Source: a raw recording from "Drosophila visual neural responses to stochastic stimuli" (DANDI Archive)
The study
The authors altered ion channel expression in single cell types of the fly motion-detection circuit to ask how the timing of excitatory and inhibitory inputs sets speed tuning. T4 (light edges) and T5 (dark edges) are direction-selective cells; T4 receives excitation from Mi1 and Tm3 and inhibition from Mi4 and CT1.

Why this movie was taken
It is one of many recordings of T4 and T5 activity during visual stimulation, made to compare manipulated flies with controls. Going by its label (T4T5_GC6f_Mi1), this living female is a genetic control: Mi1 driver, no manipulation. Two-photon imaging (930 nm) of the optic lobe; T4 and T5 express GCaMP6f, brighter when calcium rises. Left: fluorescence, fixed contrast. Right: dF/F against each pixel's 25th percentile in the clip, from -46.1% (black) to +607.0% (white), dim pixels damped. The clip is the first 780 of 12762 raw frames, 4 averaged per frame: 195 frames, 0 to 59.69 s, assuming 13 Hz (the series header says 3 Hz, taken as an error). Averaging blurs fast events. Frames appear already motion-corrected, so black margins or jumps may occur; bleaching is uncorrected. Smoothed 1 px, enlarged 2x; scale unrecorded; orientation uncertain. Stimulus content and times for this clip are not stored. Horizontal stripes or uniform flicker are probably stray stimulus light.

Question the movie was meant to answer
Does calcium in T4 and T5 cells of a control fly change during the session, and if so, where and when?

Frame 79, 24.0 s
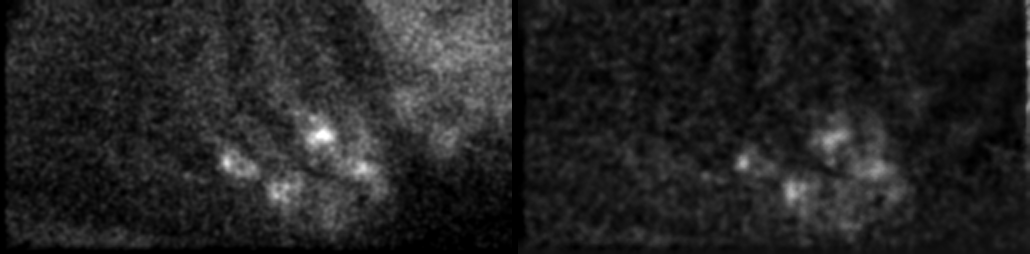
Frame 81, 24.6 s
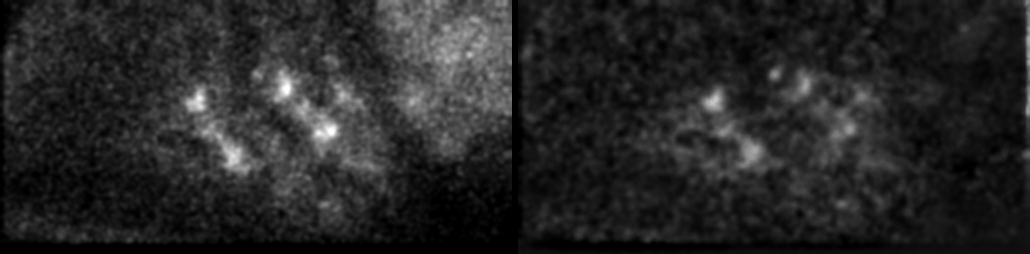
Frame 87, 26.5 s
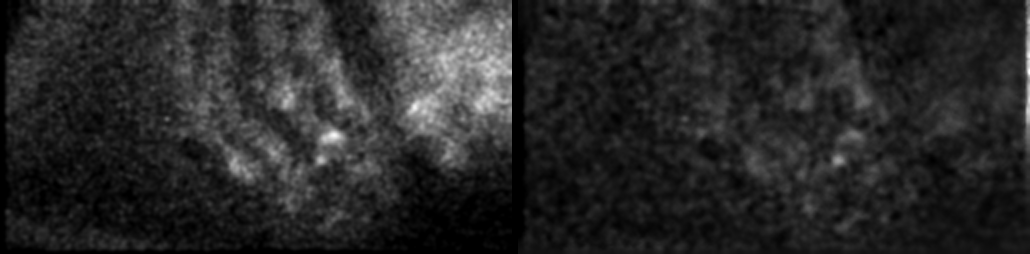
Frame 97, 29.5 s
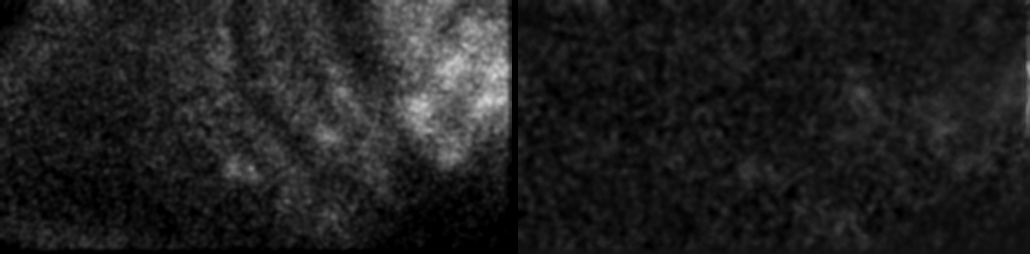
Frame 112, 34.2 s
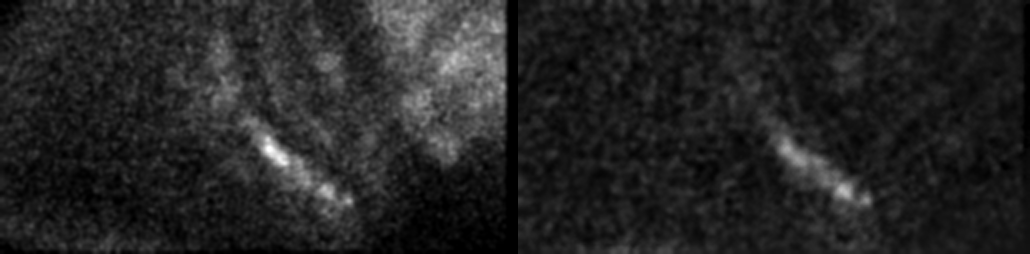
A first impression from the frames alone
Two-band waves leave a delayed response in the non-preferred layers; single-band waves do not. Seen: after the 24 s wave in the outermost and third bands, the innermost band and, more weakly, the second band rise without a front and fade only by about 29 s. After the 46 s wave in the second and innermost bands, the third and outermost bands rise and all four hold a plateau to about 51 s. The single-band waves end cleanly, apart from a brief second-band signal at the field edge near 13.5-14.2 s; the 34 s wave clears within about 1.2 s. So in two of two cases, layers the wave did not favour join late. Known: motion in the null direction hyperpolarizes T4/T5. Guess: release from that inhibition could cause a rebound, or recurrent or neuromodulatory drive could outlast the edge. The ordinary explanation is that more stimulus (mixed motion, flicker) follows only those edges.

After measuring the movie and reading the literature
Long motion-cell tails track darkening, not two-band waves
In one control fly, motion-detecting nerve cells stayed active for five to eight seconds after both dark edges and fell silent quickly after both light edges, so the tails the first reader tied to two-band waves cannot be separated from the screen turning dark.

What cannot be settled comes first: there is no stimulus log, the rest of the recording is not available here, the source paper could not be opened, and 0 of 5 other movies repeat the effect.

T4 and T5 terminals fill four lobula plate layers, each tuned to one direction. The first reader saw two-layer waves followed by seconds of activity in all layers, and single-layer waves that ended cleanly, and guessed at rebound from inhibition.

The contrast is real in 4 of 4 waves of this fly. All bands stay 0.27-1.18 above baseline at 26.5-29 and 50.5-52.5 s, but 0.02-0.08 in the quiet stretches after the other two. Three seconds after the local peak, bands carrying the single-band waves keep 0.01-0.06 of it; after the two-band waves bands keep 0.15-1.00. Averaging four frames could not make this.

It is, however, confounded. Stray screen light in the black corner brightens and darkens on a roughly 24 s cycle shared with the other movies (r 0.56-0.93). Both single-band waves fall on brightening, both two-band waves on darkening. The outermost band repeats its front direction at 12 and 24 s, the second band at 34 and 46 s. T4 answering light and T5 answering dark is the natural inference, not tested.

Late joining of non-favoured layers is not established: onsets are within about 0-0.9 s of the wave, but light bleeds between bands.

Rebound fits poorly. Favoured bands have tails too, and gain most in the second tail. Tail maps after opposite edges match (r 0.83) while wave maps do not (-0.19), and three bands are active in the opening dark hold without a wave. The better account is dark-phase activity, plausibly fed by sustained OFF inputs such as Tm9 and L3.

Several measurements go against that account. Removing the wave patterns lowers the tail match to 0.59, and to 0.23 in the outermost band. Some direction dependence remains. All-band activity of similar size also appears as light edges begin, at 8-10 and 58-60 s, so darkening is not its only occasion. The opening activity resembles the tails only weakly, tails end before the dark does, and other flies lack them. Stimulus still moving elsewhere, or behaviour, may contribute.

The nearest paper opened, PMC13211874, uses ON and OFF edges in four directions as a standard opening stimulus and describes T5 null-direction responses after blocking feedback inhibition. What is left is a one-fly residue: seconds of all-layer activity after 2 of 2 dark edges, cause unknown. I rate it mainly a stimulus confound.

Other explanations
1. Rebound of null-direction layers (first reader): about 7%. For: some non-favoured bands peak late; null-direction suppression is known in T4 and T5. Against: favoured bands have tails in 2 of 2 cases, and at 46 s the favoured bands gain most; tail maps match after opposite edges; no tail after 2 of 2 light edges although T4 also has null suppression; 0 of 5 other movies. The deciding test, voltage in layer-specific cells, cannot be run.

2. Continuing stimulus, the edge still crossing other parts of the screen or a dim feature: about 15% as whole cause, about 40% as contributor. For: stray light is still falling to about 26 and 50 s; all-band activity also appears as light edges begin elsewhere. Against: activity lasts about 3 s after stray light reaches its floor.

3. Behaviour or arousal (running, retinal movement, neuromodulator): about 18%. For: one fly only; shared hump at 48-49.5 s; activity at 8-10 and 58-60 s. Against: follows both dark edges and neither complete light edge. No behaviour recorded; untested.

4. Artefact: about 5%. Saturation touches at most 0.5% of band pixels, neighbouring tissue does not rise, and stray light is lowest in the tails. Focus change not testable in a single plane.

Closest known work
Nearest: PMC13211874 (opened, passages). T4/T5 recordings start with full-contrast ON and OFF edges in four directions to select cells; blocking C2 with C3 raises T5 null-direction responses. Same: the kind of stimulus inferred here, and T5 responses to non-preferred directions. Differs: no several-second all-layer tail in an unmanipulated fly in the passages read. Left as new: only that tail, in one fly.

PMC8371135 (opened, passages): Tm9 responds to full-field OFF with sustained calcium. Same: lasting OFF signal. Differs: upstream cell, not T5 terminals.

PMC8967382 (opened, passages): L3 is sustained and strongest at the darkest step. Differs: lamina cell.

PMC5582866 (opened, passages): null-direction suppression in all T4/T5 subtypes; selectivity about 0.8 for ON and OFF edges. Differs: no rebound or tail in the passages.

PMC6917495 (opened, abstract passage only): T5 fast depolarization and persistent offset hyperpolarization. Differs: no tail in the passage.

PMC5047565 (opened, passages): diagonal gratings activate regions shared with two cardinal directions. Relevant to two-band waves; no edge polarity or tails.

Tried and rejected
Data handling as a cause: averaging 4 frames (0.31 s) cannot make tails of 5-8 s, but it blurs onsets and limits the lateness test to one frame. The contrast floor and gamma distort dF/F (25% of dark-corner pixels are zero); saturation is at most 0.5% in bands. The dF/F panel's baseline was not used; I measured the fluorescence panel. Excerpting matters: only two dark and two complete light edges fall in the first 780 of 12,762 frames, so chance coincidence with behaviour cannot be excluded.

Motion: small shifts. Stray light as signal: lowest in the tails. Clean late joining: blocked by bleed. Baseline brightness as the source of the matching tail maps: rejected (0.83 to 0.83), but shared wave pattern accounts for part (0.59). Uncorrected cross-movie ratios were biased by stray light and were redone; 15982581 was left uncorrected because its dark mask included tissue.

